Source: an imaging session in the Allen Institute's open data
# A thin sheet of fast-motion cells in a visual cortex that fast motion quiets

When stripes race across the screen, most of this patch of mouse visual cortex quietens. Average activity falls to about half, or less, of what a plain grey screen sustains. One small population does the opposite, and it lies mostly at one depth. At 252 µm below the surface, one neuron in six is driven best by the fastest gratings shown. Only 40 µm deeper such cells almost vanish, and 86% of neurons are suppressed by the same stimulus.

That step is the most distinctive feature of this recording. It belongs to a wider picture of a cortex that is busy when there is nothing to see, and in which a strong stimulus selects a few cells while turning many others down. All measurements come from one hour in one mouse. Other work is cited where it is used, and the mechanisms are proposals.

## The circuit and the experiment

Primary visual cortex receives the retina's signals through the thalamus, whose axons end most densely in layer 4 and the bottom of layer 3. Activity passes from there to the upper layers and to layer 5. Local inhibitory cells regulate each step, and arousal changes the balance. Excitatory neurons typically prefer an edge of one orientation, and sometimes one direction of motion.

The mouse, a four-month-old male, expressed the calcium indicator jGCaMP8s across neuronal types. The indicator was tethered to ribosomes, which concentrates it in cell bodies. Excitatory and inhibitory cells cannot be told apart here, though most should be excitatory. A two-photon microscope followed 2,862 neurons in eight stacked planes, each 400 µm wide, at depths from 43 to 331 µm, about 9.5 times a second.

The top plane was sparse, as layer 1 is. Cell bodies were most crowded, and among the smallest, at 252 and 292 µm, as expected around layer 4. At 331 µm they were sparser and about 40% larger in area, so that plane may already touch layer 5. These layer labels rest on appearance alone.

Although the animal belongs to a learning study, this session had no task or reward. Head-fixed on a disc, it watched gratings drift in eight directions, for two seconds each with one second of grey between. One block varied contrast from 5 to 80% at a drift rate of 1 Hz, meaning one cycle of stripes passing per second. Another varied the rate from 1 to 15 Hz, or 25 to 375 degrees per second, at 80% contrast. After six minutes of grey, both blocks ran again. The 1,120 trials included 28 blanks with no grating. The mouse ran about 15% of the time.

Activity is given as ΔF/F, the percentage rise of a cell's fluorescence above its baseline. The population averaged 6.4% during the long grey period. Blanks gave 7.7% in the contrast blocks and 11.6% in the speed blocks. The baseline shifts between blocks, so the same slow, strong grating also reads about two points higher in the speed blocks.

## 1. Cells that prefer fast motion concentrate at one depth

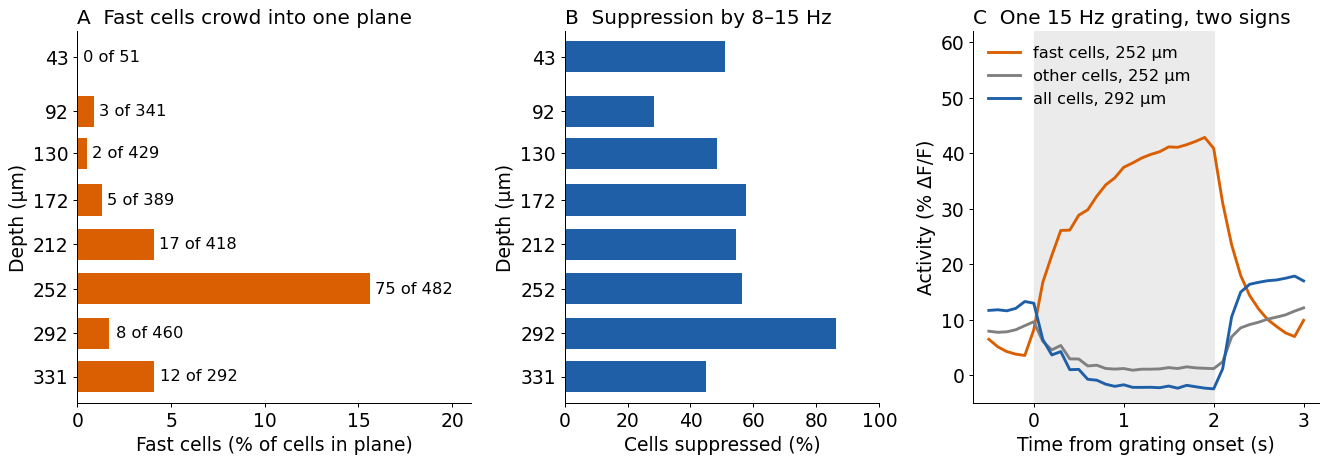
Call a neuron a fast cell if its activity, averaged over directions, peaks at 8 or 15 Hz and clearly exceeds its activity at 1 Hz and in blanks. The column held 122 fast cells, where shuffled trials yield fewer than one on average. Of these, 75 lay at 252 µm (panel A). They made up 16% of that plane, against 4% in the plane above, 2% in the plane below, 4% at 331 µm and about 1% between 92 and 172 µm.

Over all directions, the 75 cells averaged 3% ΔF/F on grey, 4% at 1 Hz, 17% at 4 Hz and 36% at 15 Hz. Fifty-five responded most at 15 Hz, so their true optimum may be higher still. They were not blind to slow motion. In their preferred direction, a strong 1 Hz grating excited 60 of them and drove the group to about 25%.

They were sharply tuned for orientation, so flicker alone does not explain their response. A fast grating in the best direction drove them to 97% ΔF/F, the opposite direction to 60%, and the perpendicular directions to about 4%. They were scattered through the plane among cells of the opposite sign. Yet they fluctuated together even on a grey screen, with pairwise correlations of 0.09 among themselves against 0.04 with other cells in the plane. This suggests shared input or mutual connections.

The sheet appeared in each half of the session, in the still mouse, and among both bright and dim cells. Of 94 fast cells identified from the first half alone, 92 again preferred fast to slow in the second. Its upper edge depends on the definition. Judged by their best direction only, 13% of cells at 212 µm and 20% at 252 µm prefer fast gratings, but still only 2% at 292 µm. The lower edge is the sharp one.

In anaesthetised mice, typical thalamic relay cells prefer about 3 Hz, and a small minority favour the highest rates tested (Tang et al., 2016, PLoS One). My guess is that a fast thalamic channel ends in a narrow band near the border of layers 3 and 4, and that these cells are its targets. A distinct cortical cell type able to follow rapid input would fit equally well.

## 2. The same gratings shut down the plane below

Gratings at 8 and 15 Hz lowered the population mean to 2.5% ΔF/F. They pushed 55% of all neurons below both their grey and their blank levels, and raised 8% above both. Suppression was most widespread at 292 µm, where it reached 86% of cells (panel B above). That plane responded well to 1 Hz gratings, at 12% ΔF/F, but fell to about zero during fast ones. Most of the fall took less than 0.2 seconds (panel C).

That is too quick for a change in blood flow. Nor is it mainly dimming of the surrounding tissue: with that background removed in full, 45% of all cells and 74% at 292 µm remain suppressed. The 292 µm plane did have the highest activity on grey, 9% ΔF/F, so it also had the most to lose.

One explanation is that fast thalamic input recruits inhibitory cells efficiently, and that only neurons with strong fast excitation escape them. The fast cells might add to this inhibition by exciting interneurons. On trials when they responded more than usual, the plane below was somewhat quieter than usual, with a correlation of −0.25. So weak a link could also reflect shared arousal, and a withdrawal of thalamic drive would look the same as inhibition.

## 3. Contrast lowers activity at rest and raises it during running

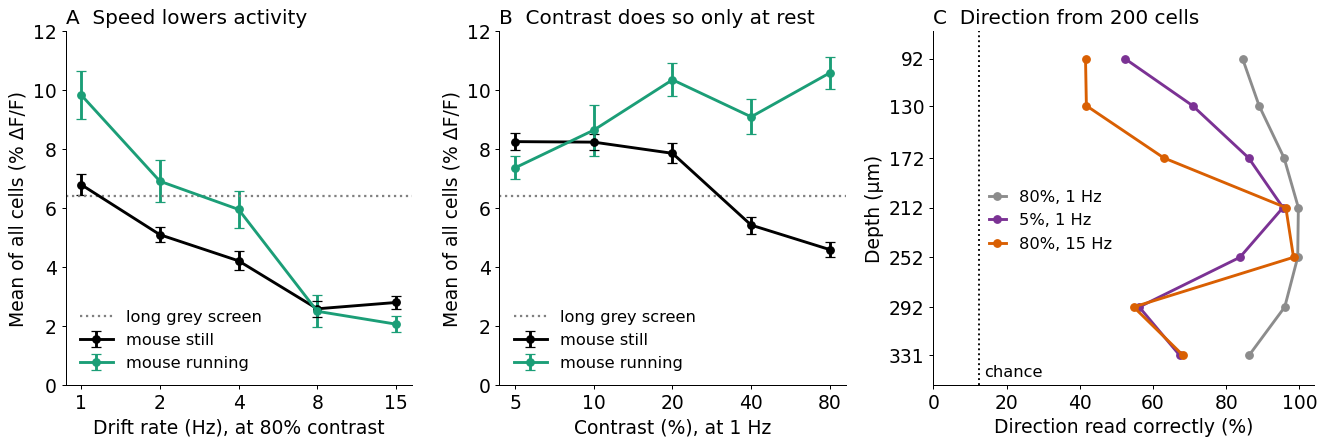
Suppression by speed held whether the mouse ran or sat (panel A). Suppression by contrast depended on behaviour (panel B). In the still mouse, mean activity fell from 8.3% ΔF/F at 5% contrast to 4.6% at 80%. In the running mouse it rose from 7.4% to 10.6%, although those two values rest on only 19 and 15 trials.

Over all trials and directions, 45% of neurons were more active at 5–10% contrast than at 80%, and 12% showed the reverse. This is mostly suppression by strong gratings. Those 45% averaged about 10.5% ΔF/F during faint gratings and neighbouring blanks alike, and 2% at 80% contrast.

Faint gratings did evoke real, selective responses. The 771 cells tuned to direction at 5% contrast in the first half of the session gave 33% ΔF/F to that faint grating in the second half, against 27% at 80% contrast and 7% on grey. Cells picked for their tuning at 80% leaned the other way, giving 20% to the faint grating and 29% to the strong one. In their best direction, 13% of all neurons clearly preferred faint gratings and 17% strong ones, with both kinds at every depth.

Earlier work offers a mechanism. Interneurons expressing the peptide VIP favour low contrast and release excitatory cells from inhibition, whereas somatostatin interneurons, which supply that inhibition, favour high contrast (Millman et al., 2020, eLife). A shift from the first group to the second could produce the decline seen at rest. That study also found a mixture of contrast preferences in layers 2/3 and 4. But it emphasised a running boost at low contrast, while here the population's boost came at high contrast.

## 4. The middle depths carry the faintest and fastest signals best

A quieter population is not an uninformed one. For a slow, strong grating, 200 cells from any plane below the top one identified which of eight directions was shown on at least 84% of trials, where chance is 12.5%. Harder stimuli separated the depths (panel C above).

At 5% contrast, accuracy was 52% at 92 µm, rose to 95% at 212 µm, and dropped to 56% at 292 µm. At 15 Hz it was 96–98% at 212 and 252 µm, against 42% in the two planes at 92 and 130 µm and 55% at 292 µm. For both stimuli it recovered to nearly 70% at 331 µm. Deeper images are noisier, but giving the 212 µm cells the measurement noise of the 292 µm plane left their accuracy unchanged.

Responsiveness is known to increase from layer 2 down to layer 4 (O'Herron et al., 2020, eNeuro). Here sensitivity peaked and then dipped. The overlap of faint and fast signals recalls the primate magnocellular pathway, which carries both. At 212 and 252 µm, 70% of the fast cells were also tuned at 5% contrast, though so were about half of their neighbours. The remaining cells at 252 µm also identified the direction of a 15 Hz grating on 92% of trials. Sensitivity seems to be a property of the whole band, with fast cells at its extreme.

## 5. Suppression is followed by a rebound

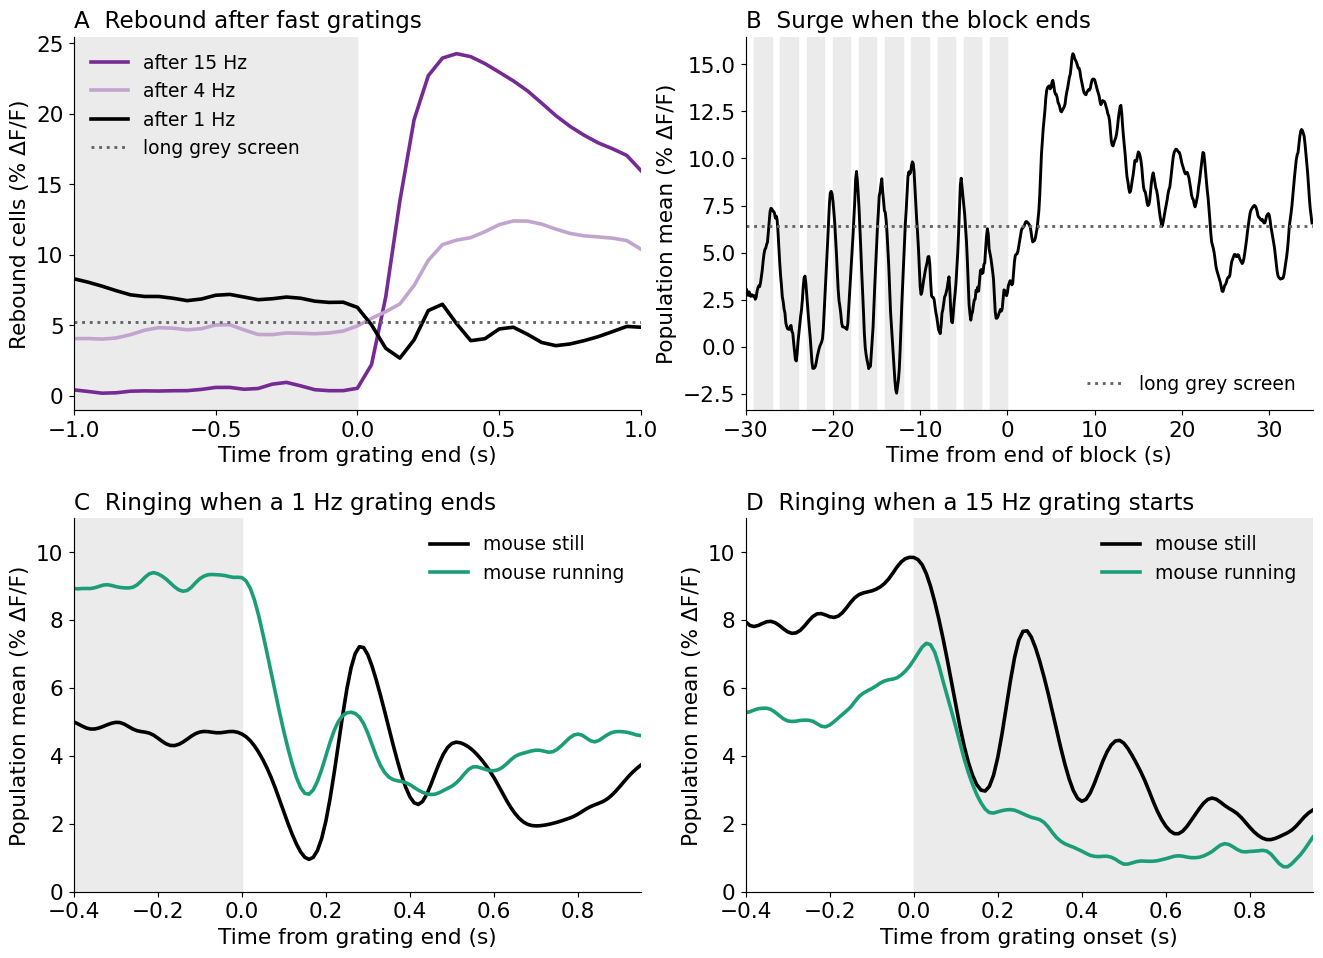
When a fast grating vanished, most cells simply recovered. But 367 neurons, 13% of the total, overshot both their grey and blank levels (panel A). Near zero at the end of a 15 Hz grating, they reached 24% ΔF/F within 0.4 seconds, almost five times their activity on grey. The overshoot grew with drift rate, and only 20 cells showed one after 1 Hz gratings. Rebound cells occurred throughout the column, making up 8–16% of each plane below the top one. Their rebound bore little relation to the direction they preferred during slow gratings.

A slower surge appeared when 14 minutes of high-contrast gratings gave way to the long grey period (panel B). After about three seconds and a brief fidget, the mouse sat still and population activity climbed to 14% ΔF/F, over twice its settled level. It subsided in about 20 seconds. No ten-second stretch during any grating block was as active. This is a single event, as the recording stopped just after the second such block.

Both effects would follow if the circuit adapts to being held down. Inhibitory synapses may weaken, or suppressed cells may grow more excitable, so that activity overshoots on release. The adaptation could also lie in the retina or thalamus. For the slow surge, a change in alertness without running remains possible.

## 6. A sudden drop in activity sets the resting cortex ringing

Slow, strong gratings ended differently. In the still mouse, activity dipped about 0.16 seconds after the grating vanished, peaked at 0.29 seconds, dipped again and peaked once more near 0.52 seconds (panel C above). That is a rhythm of about 4 Hz, which a 1 Hz stimulus does not contain. Its timing was nearly identical in both halves of the session and similar across depths.

Rhythmic activity stronger than that in 95% of grey-screen periods followed 70% of these gratings when the mouse was still, but only one of 28 when it ran. Running left just the first dip and a small bump. The rhythm followed the end of only 8–15% of fast or very faint gratings.

Fast gratings rang at their start instead, when they cut activity. At 15 Hz the population peaked at 0.27, 0.49 and 0.71 seconds, and the rhythm appeared on about 60% of still trials and none of 18 running ones (panel D). A sudden drop is not the only trigger, since the rhythm was already present late in 43% of the slow gratings shown at rest.

The first peak after a slow grating involved 55% of neurons, or 38% with the background removed, and almost none moved the opposite way. Brain movement would be expected to brighten some cells and dim others, so this looks like a true collective event. It resembles the visually evoked 3–5 Hz oscillation known from electrical recordings in awake mice (Einstein et al., 2017, Journal of Neuroscience). That rhythm has been tied to the loop between thalamus and cortex (Nestvogel and McCormick, 2022, Neuron). An abrupt loss of drive may silence thalamic cells briefly and let them fire rebound bursts together.

## 7. Running favours the deeper cells

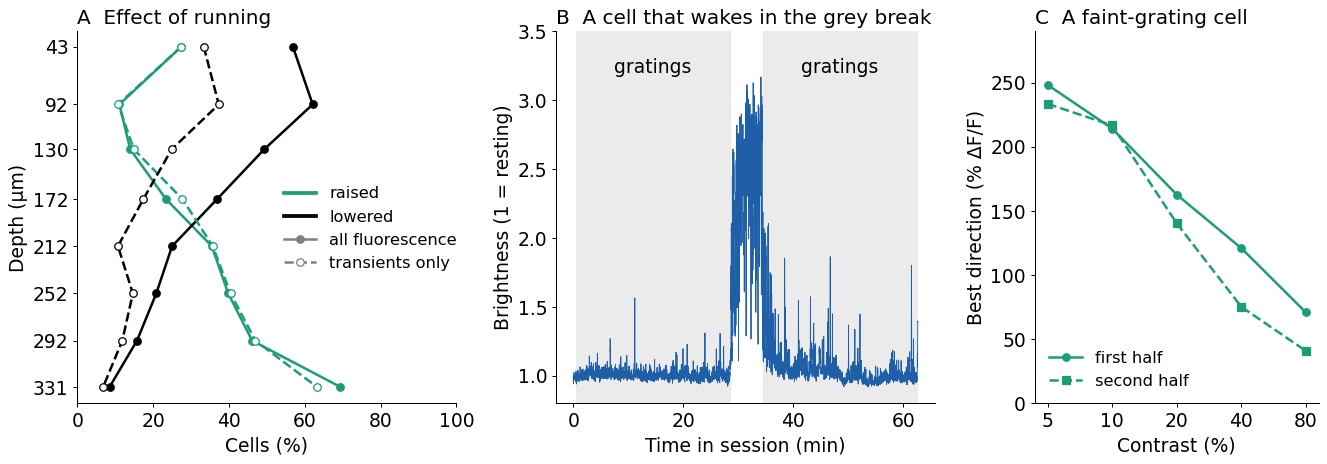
For a given stimulus, running lowered the fluorescence of 62% of cells at 92 µm and raised that of 11%. At 331 µm the proportions were reversed, with 9% lowered and 67% raised. The balance changed steadily between these depths (panel A). Individual cells kept their relation to running across the two halves of the session, with a correlation of 0.89. Running also raised the fast cells' response to 15 Hz, from 34% to 44% ΔF/F.

Part of the superficial decrease is probably optical. Blood vessels alter two-photon fluorescence during locomotion (Yogesh et al., 2025, eLife), and the background here dimmed by 1–2% in the upper planes when the mouse ran. Judged only by brief calcium transients, which slow dimming affects less, 37% of cells at 92 µm decreased, while 63% at 331 µm still increased. By that measure, total activity fell by a tenth at 92 µm, and rose by 20–30% from 172 to 292 µm and by half at 331 µm. On the grey screen, where running was scarce, only the deepest plane tended to increase, so the gain at middle depths may need a stimulus.

Acetylcholine is a plausible cause of the deep increase. Its axons signal locomotion, and stimulating them enhances responses in layer 5 while leaving layer 2/3 unchanged (Yogesh and Keller, 2024, eLife). That would not explain the decrease near the surface.

## 8. Few cells are indifferent, and a few are extreme

Some grating excited 63% of neurons. Counting only those would leave 1,073 apparently unresponsive cells, but 729 of them were suppressed by fast gratings. With changes in either direction included, 99% of neurons depended on what was shown. Only 18 responded neither to the gratings nor to their endings. These were mostly dim, and 13 lay in the top two planes, so even their indifference may reflect a weak signal.

The strangest cell lay at 130 µm (panel B above). It was nearly silent through the first 28 minutes of gratings. Fourteen seconds into the long grey period it began producing large bursts, and it went on to average 2.4 times its resting brightness while the tissue around it changed by 2%. No other cell came close. It lost most of this activity as gratings returned, and the rest over a few minutes. It may be an extreme, slowly recovering case of the neurons known as suppressed-by-contrast cells. But it stayed silent during the 20 seconds of grey that opened the session, and with only one long break, coincidence cannot be excluded.

A cell at 92 µm had an inverted contrast response (panel C). Its preferred direction evoked 244% ΔF/F at 5% contrast and 56% at 80%, with a decline at every step in both halves of the session. A third cell, at 172 µm, chiefly reported that fast motion had stopped. It averaged 21% ΔF/F during a 15 Hz grating and 172% just afterwards, against 9% after a slow one.

## What this column suggests

In this mouse, fast motion drove a minority at 252 µm hard enough to offset a suppressed majority, while 40 µm deeper few cells escaped. The usual slow, high-contrast grating would have hidden the difference. The most testable proposal is that a narrow band near the border of layers 3 and 4 holds a distinct channel for rapid motion. If so, it should recur at the same anatomical level in other animals, and its cells should share a molecular identity or a source of thalamic input. This session samples one site and one stripe width, so it cannot say how far the sheet extends, or separate speed from the rate at which stripes pass.

